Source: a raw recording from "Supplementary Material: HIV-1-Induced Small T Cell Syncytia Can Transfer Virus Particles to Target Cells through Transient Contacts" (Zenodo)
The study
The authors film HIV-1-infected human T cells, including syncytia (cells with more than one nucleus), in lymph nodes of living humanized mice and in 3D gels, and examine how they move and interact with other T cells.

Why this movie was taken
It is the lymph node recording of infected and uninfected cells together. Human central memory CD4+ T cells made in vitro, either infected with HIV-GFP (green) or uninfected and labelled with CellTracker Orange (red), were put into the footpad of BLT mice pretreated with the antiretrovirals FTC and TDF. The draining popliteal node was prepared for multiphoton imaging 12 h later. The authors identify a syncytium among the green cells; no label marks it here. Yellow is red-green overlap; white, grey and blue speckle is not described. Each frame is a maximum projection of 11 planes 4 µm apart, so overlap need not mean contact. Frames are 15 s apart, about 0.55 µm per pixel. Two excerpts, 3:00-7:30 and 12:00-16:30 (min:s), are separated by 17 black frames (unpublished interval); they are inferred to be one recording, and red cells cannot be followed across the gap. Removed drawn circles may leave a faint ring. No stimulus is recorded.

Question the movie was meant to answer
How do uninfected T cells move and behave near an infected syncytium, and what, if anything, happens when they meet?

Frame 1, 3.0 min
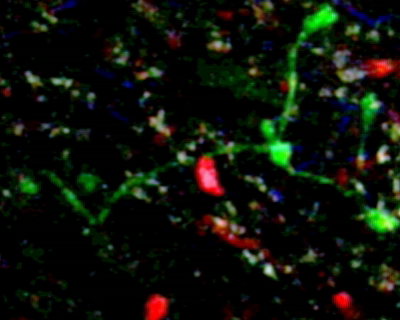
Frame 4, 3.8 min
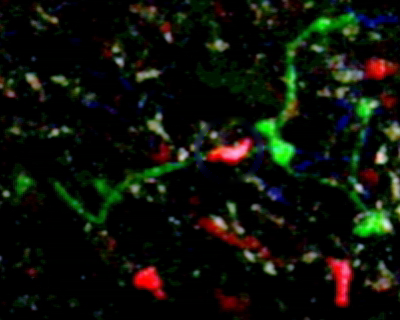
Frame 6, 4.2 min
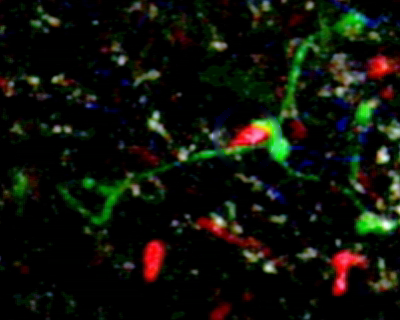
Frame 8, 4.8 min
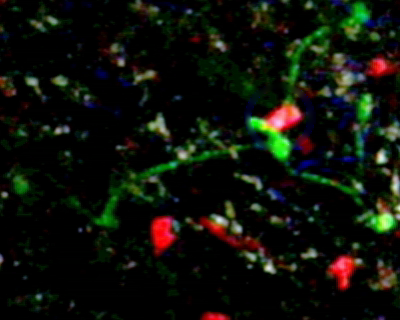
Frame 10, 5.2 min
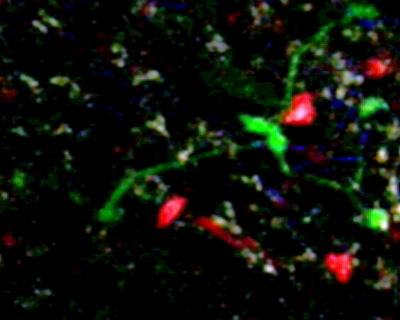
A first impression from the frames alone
A separate-looking infected lobe empties into the long process. Seen: a rounded GFP-bearing object apart from the process at 3.2 min meets it by 3.8 min. A bead appears at the junction at 4.0 min, the process between bead and bend thickens as the lobe disappears, and GFP gathers at the bend by 4.8 min. Established: Env can drive fusion, and FTC/TDF do not block it. Inference: this could be a small infected cell fusing with a syncytium, or a side branch being withdrawn. Two GFP partners cannot be told apart, so dye mixing between GFP and CellTracker Orange would miss infected-infected fusion entirely.

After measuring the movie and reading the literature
Infected cell may be pulling in a side lobe
In one event, a small green blob that looks separate joins a long arm of an HIV-infected cell and is gone within about a minute and a half, more likely because the cell drew in its own side branch than because two infected cells fused, although this film cannot prove it.

An HIV-infected, branched green cell sits in the lymph node with a long arm that bends sharply on the left. The first reader saw a separate green lobe meet this arm and empty into it, and wondered whether two infected cells had fused. What would decide this (earlier footage, single planes, a second label) is not available. Everything below concerns one event in one cell.

The lobe is real. It is pure green and set apart by a dark gap in both frames before contact. By frame 3 a bright bridge joins it to the arm, by frame 5 a bead sits at the junction, and by frame 8 it is gone. Drift and repeated frames do not explain it.

That it emptied into the arm is not shown. Between frames 2 and 6 the lobe zone lost about 5 to 25% of its signal, depending on how it is drawn, while the near arm and bend gained far more and the far arm faded. When the lobe zone then went dark the arm did not gain, and the local total fell by 37%. A round remnant persisted in frames 5-7. The projection could have produced this: it hides contact, a neck outside the stack or below the clipped display would look like a gap, and material leaving the stack would look like emptying. The excerpt starts at 3:00, so the lobe's origin is cut off.

Was it ever a separate cell? Two observations weaken that idea. Arms of this cell that look continuous at other times show comparable gaps in 7 of 38 and 7 of 29 measured frames. And one further side lobe was extended and taken back at the same bend, attached in 6 of 6 frames. Against my reading, that lobe never looked detached (0 of 1), and in the first excerpt the far arm broke in only 1 of 19 frames. Size does not decide: the lobe is small at a fixed threshold, but at half-maximum it overlaps the smallest red bodies and matches another green body nearby.

I infer withdrawal of the cell's own side branch as most likely, about 65%; a separate cell or fragment overlapping and leaving the stack, 20%; infected-infected fusion, 10%. The reader named both fusion and withdrawal, and was right that a green/red assay cannot see green-green fusion.

The source paper does not describe this lobe in the passages read, but reports small syncytia switching between elongated and compact forms, and lobes merging in gel. A review describes elongated, tethered infected cells in mouse nodes. The original intravital paper was not readable. The likeliest reading is ordinary shape change, of low interest.

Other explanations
1. A separate small infected cell or fragment overlaps or briefly touches the process and then leaves the 40 um stack: about 20%. For: a maximum projection cannot show contact; local total falls 37% in frames 6-8 as the remnant goes; another green body of the same size lies nearby. Against: bead at the junction and thickened limb, though the far arm could feed these.
2. Infected-infected fusion (small GFP cell or fragment with the branched cell): about 10%. For: gap in 2 of 2 early frames, then a bright bridge; some early loss of lobe signal; Env can fuse cells and FTC/TDF act on reverse transcription (established). Against: remnant persists, no lasting GFP gain, the one other lobe at this bend is an attached extension. Untested: no second dye or nuclear mark.
3. Noise, autofluorescence or compression: about 2%. Against: pure green, peak 125-203, coherent motion over frames 1-7.
4. Other: about 3%, such as cytoplasm pulsing along the arm with an unrelated lobe. The lower-right lobe also travels along and spreads into its process in frames 37-55.

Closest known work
Nearest paper opened: PMC4690882 (passages): same movie, cells and shape switching, including two lobes merging (S4, in gel). Differs: does not describe this event, and tests fusion only against uninfected red cells in S2. Left as new: only this single event in a node, with its cause unresolved.
PMC5289631 (opened, passages): review summarising the mouse lymph node work, i.e. elongated infected T cells with long Env-dependent tethers and small motile syncytia. Differs: no single lobe-merging event, and no infected-infected fusion in the passages returned.
PMC3470742 (tried, not in the open collection): the original intravital study, known here only through the review.
PMC4426294 (tried, not open): large syncytia with R5 virus, known only by title in the review.
PMC5823155 (abstract only): quantitative Env cell-cell fusion in lymphocytic lines; a mechanism, not this event.
PMC6950393 and PMC3970140 (abstracts only): host limits on HIV-induced cell-cell fusion; in vitro.

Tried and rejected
Summing GFP by zone to prove transfer: rejected, because the far arm empties at the same time, the local total swings from 103k to 65k, and the early lobe loss depends on the zone drawn (about 5 to 25%). Using the gap in frames 1-2 as proof of separation: rejected, because processes that look continuous at other times show such gaps. Using size as evidence against a whole cell: downgraded, because half-maximum sizes overlap. A random-path null for the gap: median 22, so 9-10 is a real on-screen gap, but random paths often cross bright speckle. Random lobe-shaped regions often reach similar sums where they cross other green structures, so the lobe's identity rests on shape and motion. The faint left blob as a second case: its link to the arm is intermittent (18.5 in frame 17, 19.6 in frame 38, mostly under 4), so attachment is unresolved. Soma seeds in a check landed off the soma in frames 12-18, 49 and 50; those frames are excluded from the 29. Second-lobe tip seeds in a check fell at the base or bend outside frames 13-15, and frames 8-10 show only a swollen bend. The null loop in a check crashed and was redone in a check. In frame 6 the lobe's component merged with the process (320 um2), so it was not used as a size.

